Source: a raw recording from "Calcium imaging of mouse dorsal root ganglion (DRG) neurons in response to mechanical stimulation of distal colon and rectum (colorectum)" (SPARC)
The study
The authors image mouse dorsal root ganglia (T12 to S1) kept alive ex vivo and still connected to the colorectum. They ask how colorectal sensory neurons respond to mechanical and chemical stimuli, and in which ganglia they lie.

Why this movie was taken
It is one of many routine recordings, not chosen for what it shows. It films the L5 ganglion of mouse 20200701 (female, 29.7 weeks, saline group). VGLUT2 sensory neurons express GCaMP6f (brighter when calcium rises); widefield. The stimulus, read from the file name, is probably graded colorectal distension (15 to 60 mmHg); onset times are not recorded. Only a small share of a ganglion's neurons serve the colon. Top: fluorescence as deposited, reduced in size. Bottom: the same field, aligned, showing each spot's rise over baseline relative to its surroundings (black none, white 4%), lightly smoothed in space and time. It hides field-wide changes; focus shifts, movement or debris can light it up, and rings or crescents are probably dust. 175 frames, about 35 s (timed from this mouse's other recordings); one frame in 12 of 2100 kept, so brief events can be missed. Scale not recorded.

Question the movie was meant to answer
Do any neurons in this ganglion change their calcium signal during the recording, and if so where and when?

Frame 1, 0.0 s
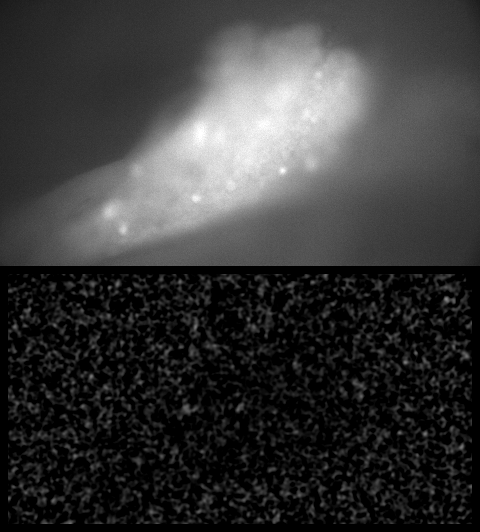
The L5 ganglion is at rest as far as this frame can show, with no neuron clearly raising its calcium. It houses the cell bodies of pseudounipolar sensory neurons, each sending one axon branch to the periphery and another toward the spinal cord. When distension stretches the colorectal wall, mechanosensitive endings depolarise and fire. Spikes travel up the axon and can invade the soma, opening voltage-gated calcium channels; calcium then binds GCaMP6f, which brightens quickly and fades over a second or so. The recording therefore probes which somata receive colonic spikes. In an earlier study of the lumbosacral ganglia L5 to S1, only 0.9% of the colorectal afferents found lay in L5, all of them high-threshold muscular ones, against 91% in L6 [PMC6513768]. Few or no responders are expected here.

The ganglion narrows at one end, probably into its nerve or root. A few compact somata stand out along one margin and near that taper, above a haze from labelled cells and fibres out of focus. Their brightness is not evidence of firing: it could reflect strong GCaMP expression, shallow position, or high resting calcium, including in damaged cells. The rise map shows only faint speckle, equally present outside the ganglion. Its strongest mid-ganglion patch fits no soma, and the same crescent appears at the same camera position in other recordings of this ganglion, so it is probably dust.

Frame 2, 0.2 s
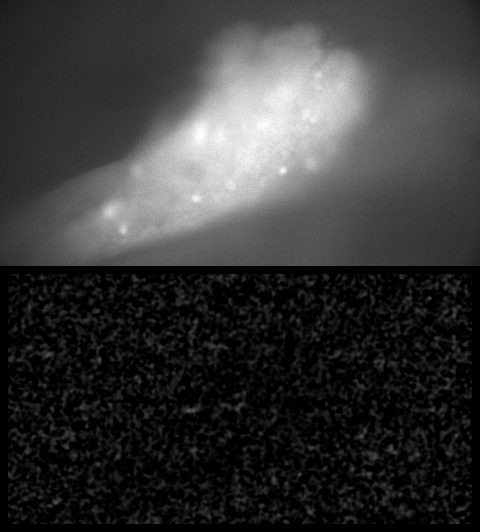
The ganglion's neurons stay quiet over these 0.2 s: no soma raises its calcium above the noise, and the bright cells along the margin and near the taper keep their brightness. GCaMP6f can report a burst of spikes within a few tenths of a second, so a strong volley reaching in-focus somata would probably have begun to show. A single spike, or firing in a deep cell, could still be lost in the haze.

The speckle weakens both inside and outside the ganglion, so its fading reflects noise rather than neurons calming down. One faint, elongated patch persists beside the large blurred bright cell in mid-ganglion. It is a crescent and not soma-shaped, and the tissue has not moved. The same outline sits at the same camera position in other recordings of this ganglion, so dust on the optics is likelier than firing. It would become interesting only if it grew into a compact, cell-sized rise.

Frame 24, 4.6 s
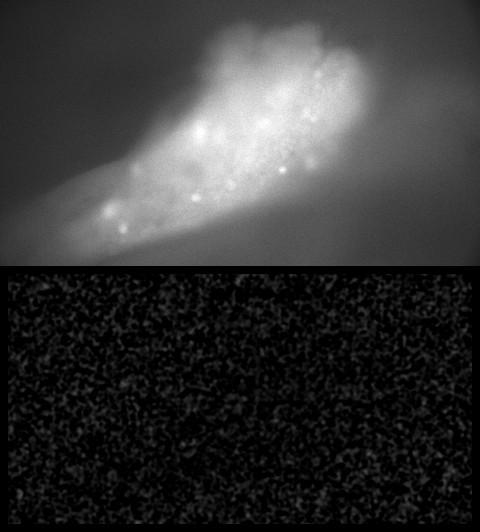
The ganglion's sensory neurons remain quiet through these 4.4 s: no soma shows a cell-sized calcium rise, and the bright cells along the margin and near the taper keep the same brightness to within the noise. The interval is longer than a typical GCaMP6f transient, and a sustained spike train would hold a soma's calcium up, so ongoing strong firing is unlikely in the in-focus cells. Sparse spikes and deep cells remain untested.

Until about 4.2 s the tissue holds still, which makes this a resting baseline. At 4.4 to 4.6 s the whole ganglion shifts by roughly a tenth of a compact soma's width. The gut is still attached through its nerves, so this may be the first sign of distension pulling on them; two other recordings of this ganglion shift at nearly the same time. The thin crescents beside the blurred mid-ganglion cell stay in place while the tissue is still and weaken once it moves, as expected of dust fixed in the optics and not of calcium entry.

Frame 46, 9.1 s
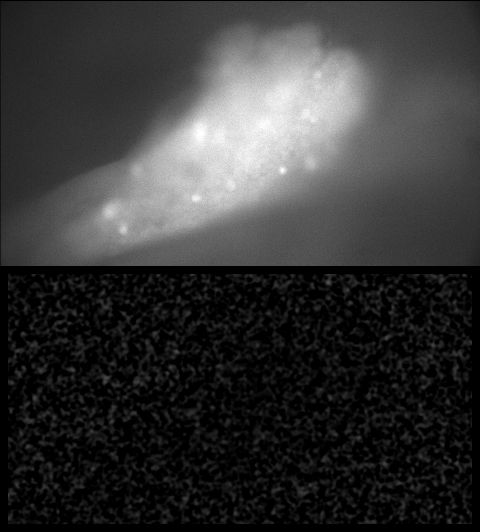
The sensory neurons stay quiet for another 4.5 s, although the colorectum is probably now being stretched. The ganglion stays displaced throughout and creeps from about a tenth to nearly a fifth of a compact soma's width, as a gut wall yielding under a held pressure might pull it. The same creep appears in other recordings of this ganglion, and this group's published protocol uses 5 s steps starting at 15 mmHg [PMC6513768], so this is probably the first step, though no stimulus record confirms it.

No soma brightens above the noise meanwhile, and the compact cells along the margin and near the taper hold their brightness. Silence at this pressure is no surprise: every colorectal afferent found in L5 in that study was high-threshold, responding at 30 mmHg and above. The map's speckle is, if anything, weaker over the ganglion than outside it, so a strong rise in an in-focus soma should have stood out. The haze still shrinks each soma's fractional rise, so a weakly firing or deep neuron could be missed.

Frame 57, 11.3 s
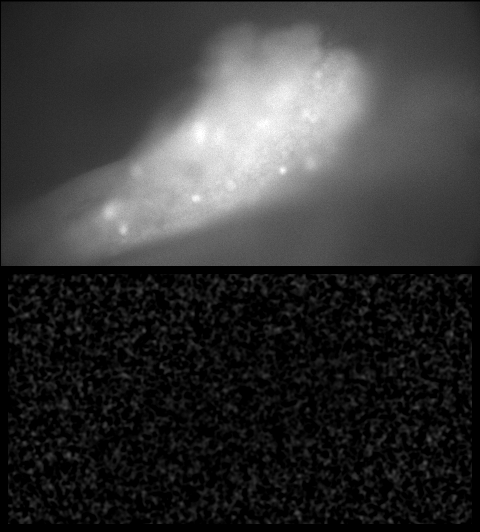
The ganglion's sensory neurons stay quiet for another 2.2 s, while the pull on the tissue is released and then applied again more strongly. At about 9.4 s the whole ganglion springs part of the way back. By 11.1 s it has moved out again, past its earlier position, to about a quarter of a compact soma's width. A 5 s hold, a short release and a larger second displacement fit the first two steps of graded distension, probably 15 and then 30 mmHg [PMC6513768].

No soma shows a calcium rise that outlasts the flicker between neighbouring frames, either at the release or at the new onset, and the compact cells along the margin and near the taper keep their brightness. Stretched mouse rectal endings can discharge for as long as stretch is held [PMC3791392], but near threshold colorectal afferents give only a few spikes in seconds [PMC6513768]. The silence therefore argues against vigorous firing in the visible cells, not against a few spikes. Many of these neurons probably serve other targets, such as skin and muscle of the hindlimb.

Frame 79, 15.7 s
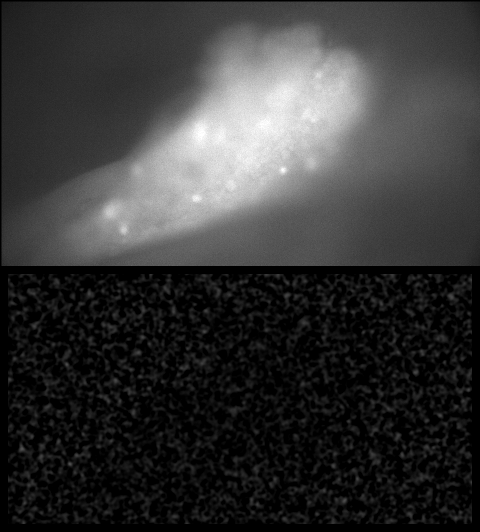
The ganglion's sensory neurons stay quiet for another 4.4 s, through what is probably the second distension step. The ganglion holds its new position to the end of this interval, with almost none of the creep seen in the first hold. If the step is 30 mmHg, as in this group's published protocol, it is above the roughly 20 mmHg taken as noxious, so high-threshold afferents of the kind reported in L5 should begin to respond [PMC6513768].

Yet no soma develops a cell-sized calcium rise, and the compact cells along the margin and near the taper hold their brightness. A faint smudge near the broad end, close to the notch in the ganglion's edge, is no stronger than the surrounding flicker and has no matching soma. The direct fluorescence of the whole ganglion stays level, which argues against a large, synchronous discharge that the rise map would hide. Failed conduction is a less complete explanation: in two other recordings of this ganglion single somata do brighten by about 3 to 5%, so at least some of its neurons can raise their calcium visibly. They may simply lie outside the cells in focus here.

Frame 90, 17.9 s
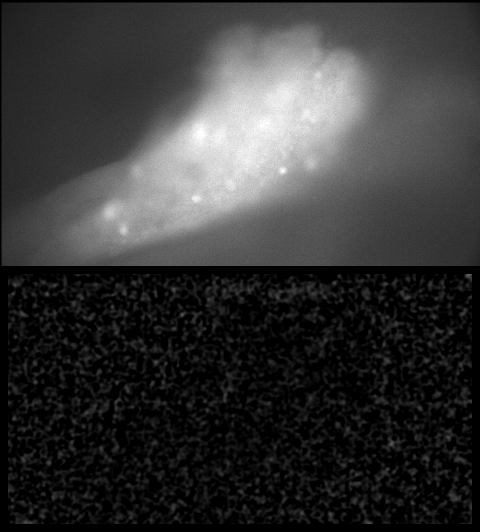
The ganglion's sensory neurons still show no calcium rise that can be assigned to a soma, while the tissue goes through another release and pull. At about 16 s the ganglion springs back to roughly half its displacement. At 17.5 s it is pulled out again, to about a third of a compact soma's width, further than before. This is the third displacement of growing size with the same spacing, so graded distension pulling through the attached nerves is now much likelier than chance drift; the step is probably 45 mmHg [PMC6513768].

By the end a faint band appears in the rise map along the outer edge of the broad end. It follows the ganglion's border rather than a cell, as a displaced or slightly tilted edge would, whereas calcium entry should fill individual somata. The compact cells along the margin and near the taper keep their brightness through both the release and the new onset. Movement makes faint rises near bright edges harder to trust, but it also gives the only timing for the stimulus.

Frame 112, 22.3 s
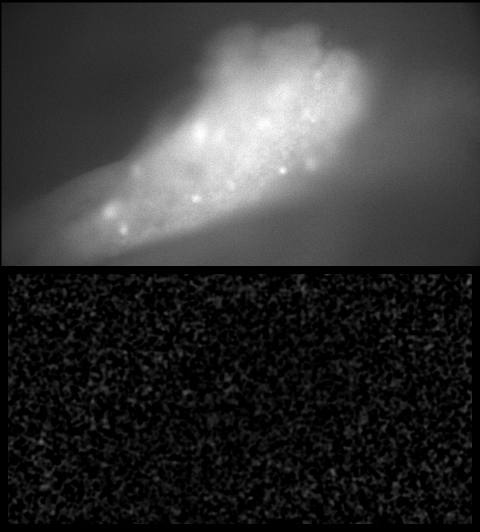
The ganglion's sensory neurons stay quiet for another 4.4 s, throughout what is probably the third distension step. The ganglion stays displaced by about a third of a compact soma's width from the start of this interval to its end. A steady displacement held for nearly 5 s suits a gut kept at constant pressure and does not suit vibration or pulsing bath flow. The faint band along the outer edge of the broad end persists too, flickering near the noise and slightly clearer near 21.5 s, as expected while the tissue border is held out of place.

No soma develops a cell-sized calcium rise, and the compact cells along the margin and near the taper hold their brightness. At a pressure of probably 45 mmHg a high-threshold afferent should be driven [PMC6513768], so a large, sustained response in these cells can be excluded. A few isolated spikes, each giving only a small rise above the haze, remain untested.

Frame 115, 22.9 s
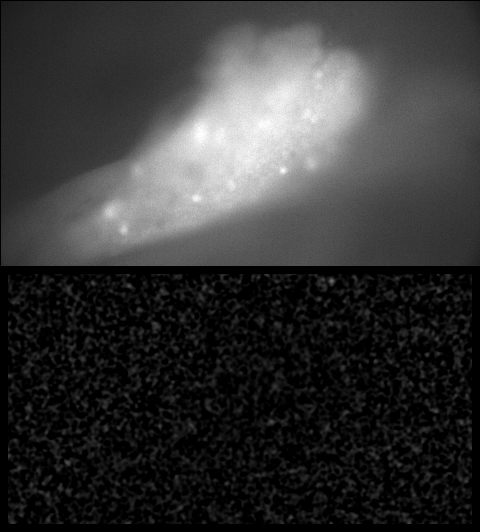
The ganglion's sensory neurons stay quiet over these 0.6 s, while the tissue springs back. Between 22.3 and 22.5 s the ganglion loses more than half of its displacement, and the band along the broad end's outer edge disappears with it. This fits release of the third distension step after about 5 s.

No soma shows a calcium rise above the flicker, and the compact cells along the margin and near the taper hold their brightness. Afferents that fire when pressure falls would be expected to show themselves now, and none does among the in-focus cells, although a single spike would be too faint. A faint arc appears at the end beside the large blurred mid-ganglion cell. It is no stronger than the surrounding speckle and lies where the optics carry a ring of dust, so it is not calcium entry. The most distinct speck in the rise map lies just outside the ganglion, where no soma is visible, which shows how bright a spot can be without any neuron firing.

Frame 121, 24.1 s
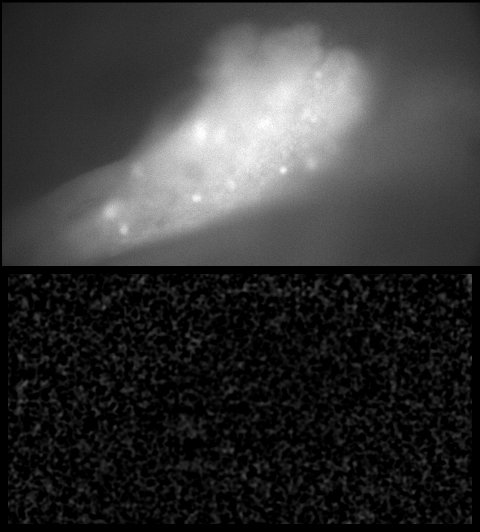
The ganglion's sensory neurons show no secure calcium rise over these 1.2 s, which run from the slack period into a fourth pull on the tissue. At 23.9 to 24.1 s the ganglion is displaced again, now by almost 40% of a compact soma's width, the furthest yet. The blank border of the frame widens at the end because the alignment has corrected for it. A fourth and largest step fits 60 mmHg, the last pressure of the published series [PMC6513768].

From about 23.7 s a faint, diffuse smudge persists between the large blurred mid-ganglion cell and the margin, next to a darker patch in the fluorescence. It barely exceeds the speckle, no sharp soma lies beneath it, and the neighbouring dark patch is dimming slightly, which makes the smudge look raised by comparison. That favours a small shift of the patch over a deep neuron firing. The compact margin cells keep their brightness; faint flecks near two of them are no stronger than noise. Calcium entry would be favoured if the smudge grew into a compact rise and then decayed while the tissue held still.

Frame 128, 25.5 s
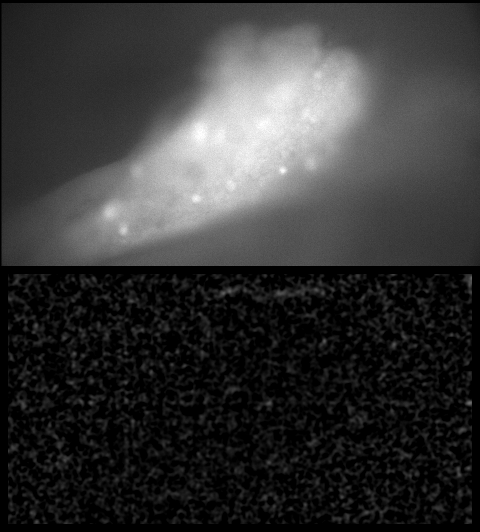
The ganglion's sensory neurons still show no calcium rise that can be assigned to a soma, even though the gut is probably held at its highest pressure. The ganglion keeps its large displacement steadily from the start of this interval to its end. The band along the outer edge of the broad end returns with it and strengthens. It traces the border of both lobes, where the lobes have moved slightly differently from the tapered end, rather than filling any cell body. Such uneven movement suggests the ganglion is pulled or tilted from one side, as traction through an attached nerve could do.

Faint streaks near the blurred mid-ganglion cells barely exceed the speckle, and dust there can mark the same displacement. The smudge near the dark patch flickers and is lost by the end without becoming a compact rise, which weakens the deep-neuron reading. The compact margin cells hold their brightness. At a probable 60 mmHg, where high-threshold afferents respond [PMC6513768], this is the most telling silence so far.

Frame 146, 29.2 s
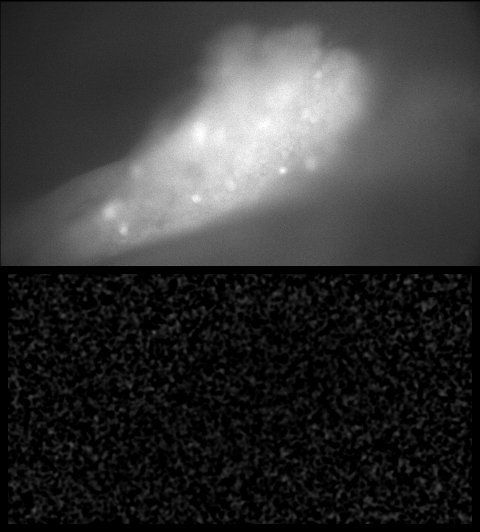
The ganglion's sensory neurons still show no secure calcium rise through the rest of the largest displacement and its release. The ganglion stays pulled out, by about 40% of a compact soma's width, until 28.8 s, then springs back by 29.2 s. The hold lasts nearly 5 s and is the fourth in a growing series, as expected of the last step of graded distension, probably 60 mmHg [PMC6513768]. The band along the outer edge of the broad end persists through the hold and is gone by 29.2 s, while the frame's blank border narrows as the alignment follows the tissue back.

From about 27.4 s faint arcs appear beside the large blurred mid-ganglion cells. They are the opposite sides of the same rings whose other edges showed at the start, and other recordings of this ganglion carry them at the same camera position. They are therefore dust left behind as the tissue moves, not cell edges and not calcium. The compact margin cells keep their brightness throughout, so neither the highest pressure nor its release drives a strong response in them.

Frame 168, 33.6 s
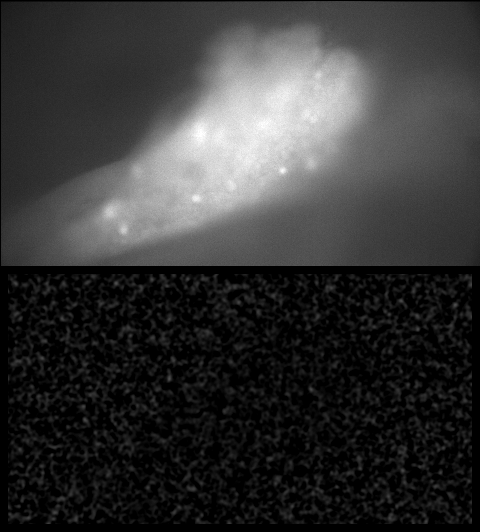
The ganglion's sensory neurons show no secure calcium rise over these 4.4 s, after what was probably the last distension step. The tissue does not return fully to its starting place but rests about halfway between there and its furthest displacement, with only tiny further shifts. The gut or its nerves may have relaxed incompletely, or the whole preparation may have drifted. No after-discharge appears in any in-focus soma.

A faint smudge appears at 30.0 s beside the dark patch in mid-ganglion, where the earlier smudge flickered, weakens and fades after about 31.6 s. The direct fluorescence there does not rise at all: it falls slightly, while the dark patch beside it falls more, so the smudge is bright only by comparison. A small shift or focus change of that patch explains this better than calcium entry, and it comes after pressure has dropped. A fleck near the taper at 32.8 s is gone by the end. The compact margin cells keep their brightness. No in-focus neuron has shown the sustained rise expected of an afferent firing vigorously under a held stretch.

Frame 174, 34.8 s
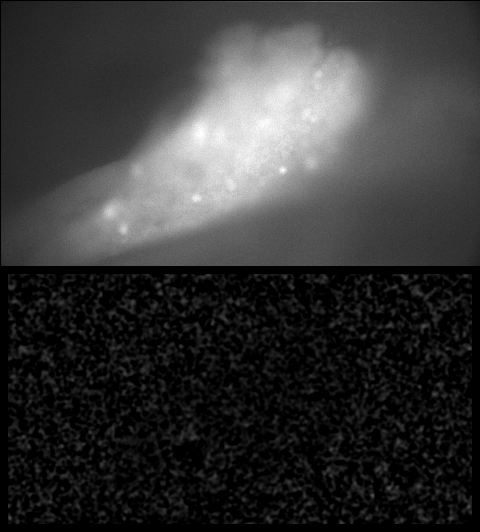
The ganglion's sensory neurons end the recording without a secure calcium rise, and the tissue now rests without any new pull. From about 34.4 s a very faint smudge returns at the dark mid-ganglion patch, beside an area where the speckle is blanked out. It barely exceeds the flicker and fills no visible soma, and the direct fluorescence there does not brighten, so a slight focus or position shift remains likelier than firing in a deep neuron. The compact somata by the margin and taper keep their brightness.

Over 35 s, then, the answer is negative for the in-focus neurons: none shows a sustained or repeated, cell-sized rise, although the tissue was displaced four times for about 5 s each, probably by steps of 15, 30, 45 and 60 mmHg. An absent stimulus is therefore an unlikely excuse for the silence. It fits an L5 ganglion whose visible cells mostly serve non-colonic targets. Spikes failing to reach these somata would look the same, and single spikes or weak firing within the haze remain untested.

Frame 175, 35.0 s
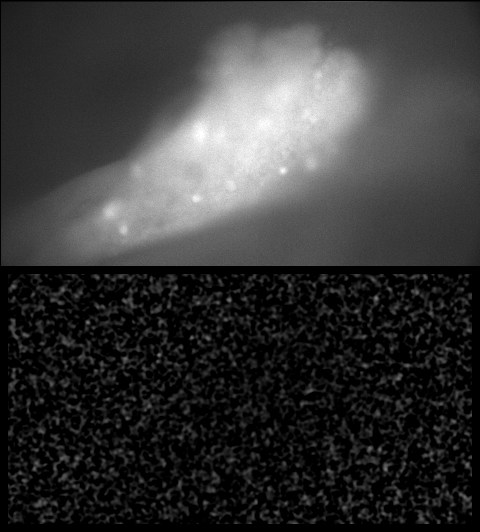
The ganglion's sensory neurons finish as quiet as they began: no soma raises its calcium in these last 0.2 s, and the compact cells by the margin and taper keep their brightness. The speckle strengthens across the whole field, including outside the ganglion where there are no labelled somata, so it is not neurons becoming active together. It resembles the stronger speckle of the very first frame, probably because time smoothing has fewer frames to average at either end of the recording.

The faint smudge and blanked area at the dark mid-ganglion patch can no longer be told from this noise. The stronger noise could also hide a weak rise, so this last frame adds little by itself. The negative answer for the in-focus neurons stands.

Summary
The L5 ganglion houses pseudounipolar sensory neurons whose axons link peripheral targets to the spinal cord. If colonic stretch makes an ending fire, spikes can invade the soma, open voltage-gated calcium channels and brighten GCaMP6f. Here the visible somata stayed quiet from 0.0 to 35.0 s: compact cells along the margin and near the taper kept their brightness, and the rise map showed speckle inside and outside the ganglion alike.

What changed was the ganglion's position. It was pulled out and released four times, held at 4.6–9.3, 11.1–15.9, 17.5–22.3 and 24.1–28.8 s, each time further, up to about 40% of a compact soma's width. Four holds of about 5 s match this group's published distension steps of 15, 30, 45 and 60 mmHg [PMC6513768]. The same series appears in other distension recordings and not in one of mucosal shear, so the attached gut probably pulled on the ganglion. The band along the broad end's outer edge is the displaced border. The mid-ganglion arcs are dust, found at the same camera position in other recordings.

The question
No neuron shows a convincing calcium change at any time or place. For in-focus somata this is a fairly clear negative for sustained or repeated strong firing, through all four probable steps and their releases. Two other recordings of this ganglion show what a response looks like: single, compact somata rising about 3 to 5%. Nothing comparable appears here, so neurons in L5 can brighten, but not the ones in focus in this recording. A lone brief rise below about 3%, the few spikes that colorectal afferents can give near threshold, and deep cells under the haze remain untested; the brightest mid-ganglion cell is partly saturated. The smudges by the dark mid-ganglion patch (23.7–24.1, 30.0–31.6 and 34.4–34.8 s) are relative: at 30.0–31.6 s the tissue there dimmed slightly less than its neighbours. Stimulus timing is inferred from the movement. The silence does not show that L5 lacks colonic afferents; in an earlier study it held 0.9% of the colorectal afferents found in L5 to S1, all high-threshold [PMC6513768].

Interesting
1. The ganglion's displacement seems to record the distension: its onsets, releases and growing size follow a four-step series, and it crept during the first hold as a yielding gut wall might. Confidence is high that it follows the steps and moderate that the pull comes through the nerves; fluid or chamber movement at valve opening is possible. Recording pressure with ganglion position, then cutting the nerve slack or clamping the nerve, would test it.

2. A few compact somata stay much brighter than their neighbours. They may express more GCaMP, lie shallower, or hold high calcium because they are damaged. The steady brightness is clear; its cause is unknown. Ratiometric calcium imaging, a viability dye and a closing high-potassium pulse would separate these.

3. Responding somata appear in other recordings of this ganglion, probably at other focal depths, but not in this one. Colonic neurons may lie mostly at certain depths, or too few exist to sample each plane; confidence is low. Imaging all depths during one distension series, with retrograde tracing from the colon, would tell.

